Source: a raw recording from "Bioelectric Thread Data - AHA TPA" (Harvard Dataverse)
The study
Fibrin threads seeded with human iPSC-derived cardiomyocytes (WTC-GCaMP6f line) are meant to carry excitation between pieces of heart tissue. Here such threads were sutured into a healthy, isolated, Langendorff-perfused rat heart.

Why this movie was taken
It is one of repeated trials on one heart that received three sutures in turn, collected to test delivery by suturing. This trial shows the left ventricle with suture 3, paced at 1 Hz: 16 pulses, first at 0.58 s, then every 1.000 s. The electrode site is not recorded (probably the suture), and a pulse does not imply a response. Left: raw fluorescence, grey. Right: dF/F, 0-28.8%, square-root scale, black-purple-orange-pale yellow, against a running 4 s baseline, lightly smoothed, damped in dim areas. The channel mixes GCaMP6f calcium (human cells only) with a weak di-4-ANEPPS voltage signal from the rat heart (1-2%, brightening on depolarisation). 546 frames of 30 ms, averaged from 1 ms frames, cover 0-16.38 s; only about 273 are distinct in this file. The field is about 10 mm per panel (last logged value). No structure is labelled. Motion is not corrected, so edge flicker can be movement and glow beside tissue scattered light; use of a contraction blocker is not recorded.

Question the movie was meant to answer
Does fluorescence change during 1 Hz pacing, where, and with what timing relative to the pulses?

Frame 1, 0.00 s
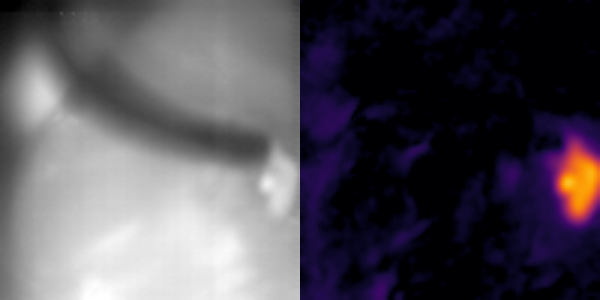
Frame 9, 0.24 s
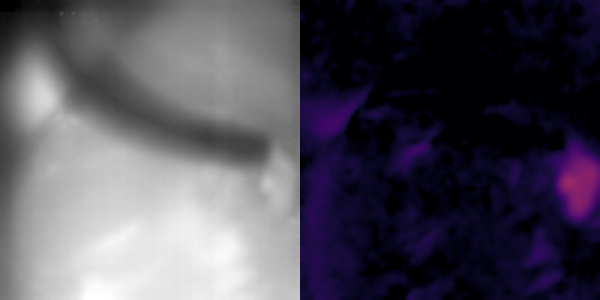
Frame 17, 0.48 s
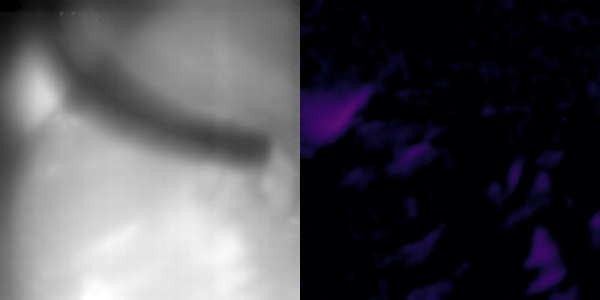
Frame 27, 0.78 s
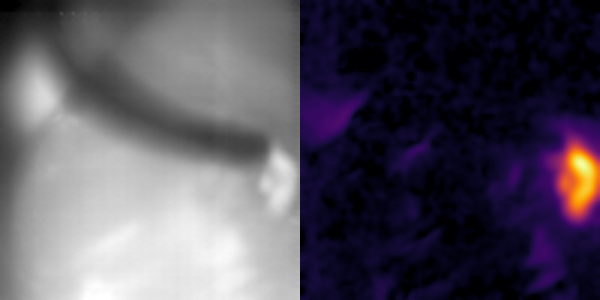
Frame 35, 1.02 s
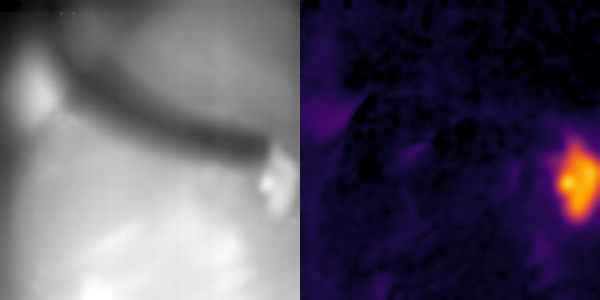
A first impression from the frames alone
One host beat in each cycle meets a probably recovered graft and still fails to trigger it. The notes rule out fixed 3:1 host drive by drift, but phase gives a second test. The host flash at 0.87 s comes 0.29 s after the pulse and the next about 0.63 s after it; by the end this beat falls about 0.70 s after the pulse (15.30 s after the 14.58 s pulse). A sister trial at 1.5 Hz, one pulse per 0.667 s, was followed nearly every time, so the graft is probably excitable at about that phase. No extra transient appears there in any cycle of the kymograph. Nor does host contraction tugging on the graft trigger a beat. This is evidence against host-to-graft conduction, stronger late in the run than early.

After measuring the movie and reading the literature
Rat heartbeats do not trigger recovered human graft
Human heart cells sutured onto a beating rat heart answered every 1 Hz pacing pulse, but none of 24 rat beats that arrived 0.64-0.88 s after a pulse, when the cells had probably recovered, set off a visible extra full-sized response; this was one heart and one suture.

What speaks against a strong claim comes first. The proper test, paired pulses at 0.64-0.70 s, cannot be run on these files. The 1.5 Hz trial that the reader used as a control is confounded, because a host beat fell 0.02-0.07 s before every pulse. The upstroke detector misses injected responses of 10 dF/F points and finds only 19 of 37 at 15 points, though all 37 at full size.

What is seen is still clear. The ventricle flashes every 0.335 s and slides slowly against the 1 Hz pulses, so its late beat moves from 0.641 to about 0.70 s after the pulse. The graft answers all 16 pulses, 61 ± 2 ms later, while its lag from the preceding host beat changes from 92 to 16 ms. No full extra transient follows any of 15 late host beats here or nine in the other 1 Hz trial, at 0.77-0.88 s. That is 0 of 24. Adding the 1.5 and 2 Hz trials gives 0 of 37, but all 13 added beats follow a failed pulse. Averaged over beats or cycles, any graft response is at most about 1% of a transient.

Had the graft recovered? Probably, not certainly. At 2 Hz a pulse 0.5 s after a capture succeeded in 8 of 20 cases, and in 5 of 11 after a 1 s interval, at scattered host phases. Latency lengthens at 1.5 Hz before a dropped beat, so recovery is relative. The missed 2 Hz pulses cluster in host phase (p = 0.07), leaving room for a host influence.

Could processing produce this? Frames are 30 ms averages, with perhaps half distinct, gamma-compressed, and the field edge may cut the patch. That can hide small or brief signals and responses outside view, but not a calcium transient lasting hundreds of milliseconds. The whole recordings were used. The dF/F panel's running baseline was not used for the graft traces.

The best explanation is no effective host-to-graft excitation in this one preparation, about 80% likely. The cause is untested: no gap junctions yet, sheared cells (a challenge named in the record) or poor contact. The tugging claim is unsupported, since host-locked motion at the bar end is only 1-6 um.

The nearest paper opened, PMC12477673, reports drifting delays and no gap-junction evidence in acutely implanted human tissues, with intermittent entrainment. PMC4498815 reports uncoupled patches on rat hearts at four weeks. What is left as new is a phase-specific count for a sutured, paced thread. It is expected, and from one heart.

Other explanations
1. Weak, subthreshold or phase-dependent coupling, or relative refractoriness. For: 12 of 33 pulses missed at 2 Hz and prolonged latency; host-phase clustering of misses, p = 0.07. Against: 0 of 9 in 023 at 0.77-0.88 s. About 15%; not separable from zero coupling here.
2. Patch not touching myocardium. For: earliest activation (t50 about 0.10 s) beside the tip of the dark bar, probably the electrode; latest 0.215 s. Not excluded; a cause of non-coupling, not an alternative to it.
3. A small or sub-regional response hidden by the decaying transient or outside the field edge. Averages leave about 1% of a transient, but injected responses of 10 points or less in single beats go undetected. About 5% for a rare partial response.
4. Mechanical triggering fails. Scarcely tested: host-locked motion is 12-38 um in the ventricle but 1-6 um at the bar end. The reader's tugging claim is unsupported.
5. Host flashes are motion artefact. Against: regular brief brightening in separate regions. Under 3%.

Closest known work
Nearest: PMC12477673 (opened, passages). Human iPSC mini-EHTs implanted acutely into Langendorff rabbit hearts. Same: acute setting, calcium against host beats, drifting delay as the sign of non-entrainment, no dye-transfer evidence of gap junctions, pacing limits of the graft. Differs: spontaneous buried grafts, intermittent entrainment in 5/6 contracting and 1/9 arrested hearts, attributed to field effects.
PMC4498815 (opened, passages): GCaMP3 human patches on rat epicardium uncoupled in 6 of 6 at 4 weeks, while detected intramyocardial grafts were coupled. Same: human GCaMP graft in rat heart ignoring host beats. Differs: weeks in vivo, infarct, scar barrier, spontaneous rhythm.
PMC7523067 and PMC9007348: openings only.
Left as new: the same kind of result in a sutured fibrin thread, with a paced graft and a drifting host beat giving a phase-specific count (0 of 24).

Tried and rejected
- Small host-triggered rise: the averaged bump is brief and below that of the host ventricle; rare small single-beat responses remain possible.
- 1.5 Hz trial as a clean excitability control: rejected, host near 2:1 phase with the pulses.
- Partial activation at 1.5 Hz: all four sub-regions respond.
- The eight 0.5 s captures in 027 as hidden host triggers: their lag from the host beat is scattered (onset 15-240 ms after it), unlike fixed conduction; host modulation stays open (p = 0.07).
- A second spot in 027 fires twice (about 1.75 and 8.75 s), after the patch upstroke and before the next host peak.
- 018 as an unpaced control: framing differs, glow decays at the start.
- Single-beat detection of 10-point responses: withdrawn.

